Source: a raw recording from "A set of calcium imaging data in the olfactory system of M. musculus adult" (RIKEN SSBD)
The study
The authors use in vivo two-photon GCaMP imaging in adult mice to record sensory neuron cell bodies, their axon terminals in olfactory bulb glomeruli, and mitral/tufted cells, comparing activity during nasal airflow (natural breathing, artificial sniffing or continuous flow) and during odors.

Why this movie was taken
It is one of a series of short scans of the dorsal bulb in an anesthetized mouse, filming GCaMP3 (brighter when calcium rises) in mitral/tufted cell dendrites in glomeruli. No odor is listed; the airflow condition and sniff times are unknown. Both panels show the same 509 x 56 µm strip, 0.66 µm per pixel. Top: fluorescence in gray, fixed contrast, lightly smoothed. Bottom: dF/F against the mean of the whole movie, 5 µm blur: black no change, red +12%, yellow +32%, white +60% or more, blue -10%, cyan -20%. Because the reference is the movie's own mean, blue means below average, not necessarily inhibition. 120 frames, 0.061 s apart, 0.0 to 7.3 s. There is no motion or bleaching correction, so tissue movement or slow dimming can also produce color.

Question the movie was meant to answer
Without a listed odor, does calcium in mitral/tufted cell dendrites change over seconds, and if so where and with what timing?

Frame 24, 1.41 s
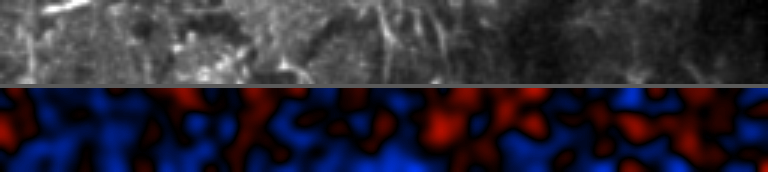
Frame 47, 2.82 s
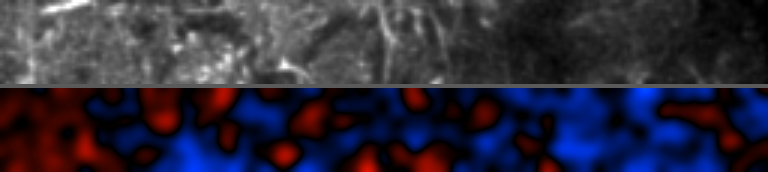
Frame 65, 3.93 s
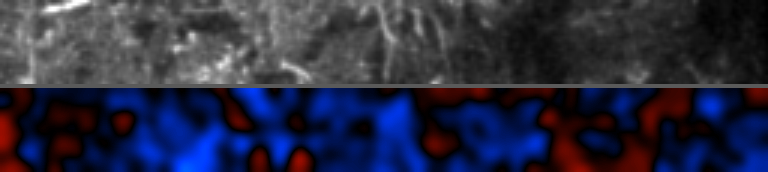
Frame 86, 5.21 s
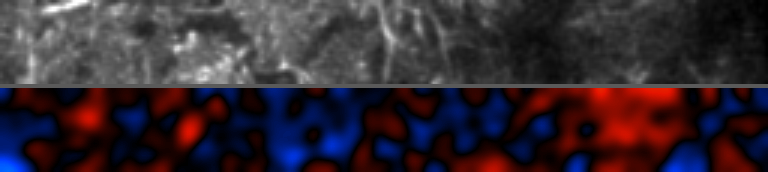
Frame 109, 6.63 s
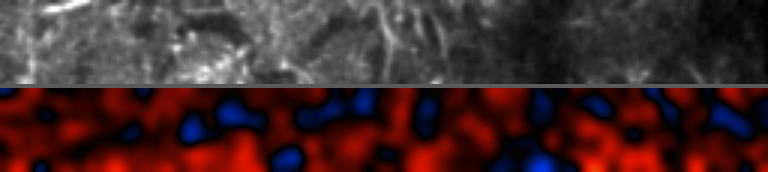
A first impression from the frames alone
A 0.36 s rhythm reaches adjacent territories in a repeated order. Seen: the territories pulse regularly. The neuropil around the arching process and shafts is often already raised (4.78 s, 5.83 s) or already low (6.44 s) when the granular tuft and dim territory have not followed. Notes estimate about 30 ms lead over the tuft and about 25 ms more to the dim territory. Established: anesthetized rodents breathe 2-4 times per second, and airflow can drive sensory neurons. Inference: one airflow cycle drives glomeruli at different delays, without a listed odor. The delays are below one frame, so they rest on averaging many cycles.

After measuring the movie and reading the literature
Neighbouring smell-map patches pulse at fixed, different delays
With no odor listed, patches in three strips of mouse olfactory bulb brighten about 2.8 times a second, probably with each breath, and patches keep stable delays of tens of milliseconds relative to one another.

Breathing was not recorded with this movie, so the cause of its rhythm cannot be tested here. The timing can. All three named territories pulse 20 times in 7.3 s, at 2.785 Hz.

The harder claim is a repeated order with delays shorter than one frame. A scanned image is not taken all at once, so I measured scan delay first. In three regions the lag falls by 43-56 ms from top to bottom, close to the 61 ms frame. Rows are therefore acquired downward, while left-right delays are almost unbiased. After correcting each row, the neuropil around the arching process leads the granular tuft by 43 ms and the dim territory by 56 ms, each in 19 of 19 blocks of about one cycle. The tuft leads the dim territory by only 13 ms, in 17 of 19. Cut into 12 pieces each, the tuft and dim territory lag the neuropil in every piece. Injected delays of 13, 43 and 82 ms are recovered within 2 ms on average. The order is real. The reader's first step was too short and the second too long, as uncorrected scan time would make it.

The first half of the movie predicts the phase map of the second (r 0.80). Two further strips show the same rhythm with their own stable maps (r 0.87 and 0.84). That is 3 of 3 testable movies for the general pattern, and one for this particular order.

Several results narrow the reading. Phase jumps do not coincide with brightness edges in any movie, so I cannot claim that each patch is one glomerulus. The dark gap is late on average (+82 ms) but mixed, +33 to +118 ms. The dark corner, meant as a silent control, shares some of the rhythm when averaged over all rows, which suggests a shared background. In-plane movement is at most 0.13 um in the three movies, though weakly related to brightness in movie 64. In the main strip, image gradients explain at most 7% of the cycle. Movement in depth and blood volume are not excluded.

The favoured reading is breathing-locked activity with different local phases. That the rate is breathing, and that airflow drives it, is inferred. Delayed sensory input, local inhibition and cell type would look alike.

This is expected biology. The nearest paper I opened, PMC7378796, reports sniff-locked activity without odor and preferred phases across glomeruli at sensory terminals. The probable source, Iwata et al. 2017, could not be opened; I recall, untested, that glomerulus-specific airflow phase is its central result. Only this field's particular delays are left as new. I score the finding as real but ordinary.

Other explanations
1) Row-scan delay: real (43-56 ms top to bottom) and it inflates tuft-to-dim, but the order survives correction and shared rows. About 2% as the whole explanation.
2) Breathing-related movement: in-plane shift at most 0.1 um and uncorrelated with brightness in the main strip (r -0.07). In movie 64 r is -0.24 to -0.25, a weak link. In the main strip gradients explain 1-7% of the cycle, local fluorescence 53-84% in the main regions and 32% at the left edge. A spatially constant term does nearly as well (46-70% in those regions), so this test excludes in-plane shift, not movement in depth. About 12%.
3) Breathing- or pulse-linked blood volume (pulse aliased by the frame rate): not tested; about 4%.
4) Travelling wave: order is not monotonic along x, with abrupt jumps, e.g. +58 to -95 ms between adjacent tiles in movie 64. About 2%.
5) Mixing of a shared out-of-focus signal with local ones, as a modifier: the dark corner's coherence fits it. The prediction that weak tiles have the most extreme phase is not clearly met (rho -0.20, p 0.07 in the main movie; +0.31 and +0.40, opposite sign, in the others).

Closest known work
PMC7378796 (opened), nearest: sniff-locked activity without odor in anesthetized mice, with preferred-phase distributions across glomeruli. It uses sensory axon terminals and projection-neuron cell bodies with recorded breathing; here it is dendrites, without a breathing trace. What is left as new: only this field's particular delays.
Iwata et al. 2017 (no PMC id, not opened): probable source.
PMC13116878 (opened): basal glomerulus-specific activity partly driven by airflow; awake mice, slow calcium, not phase.
PMC5179112 (opened): respiration-locked mitral/tufted firing without odor; electrophysiology and model.
PMC6597857 (opened): clean-air inhalation excites 22/231 superficial tufted cells and 0/89 mitral cells; somata, artificial inhalation. Its rarity goes somewhat against such widespread pulsing.
PMC5890244 (opened): baseline preferred sniff phase of single mitral/tufted cells; awake electrophysiology.
PMC8691435 (opened): honeybee airflow responses; cites Iwata et al.
PMC6986879 (opened): searched only for a citation of Iwata et al.; no match.

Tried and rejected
Rejected as full explanations: duplicate frames and saturation, in-plane drift, row scan time, filter choice, pixel noise, shuffled phase maps, travelling wave. Detection control: injected delays recovered. Dropped after testing: that phase borders follow visible structure (no match with brightness edges, 3 of 3 movies), the dark gap as a single late unit, and the dark corner as a silent control. Regional coherence exceeds phase-randomised surrogates (tuft 0.96 vs 0.76, dim 0.93 vs 0.80, gap 0.80 vs 0.67, left 0.75 vs 0.61), but so does the dark corner. Frequencies printed in checks were wrongly scaled and are not used.

PROCESSING: the decoded movie is lightly smoothed, compressed and display-scaled with an unknown offset. Spatial smoothing can only blend neighbouring phases; an offset changes amplitude, not phase; temporal effects of compression were not tested. The delays come from all frames, not excerpts, and from the gray panel, not the color panel.

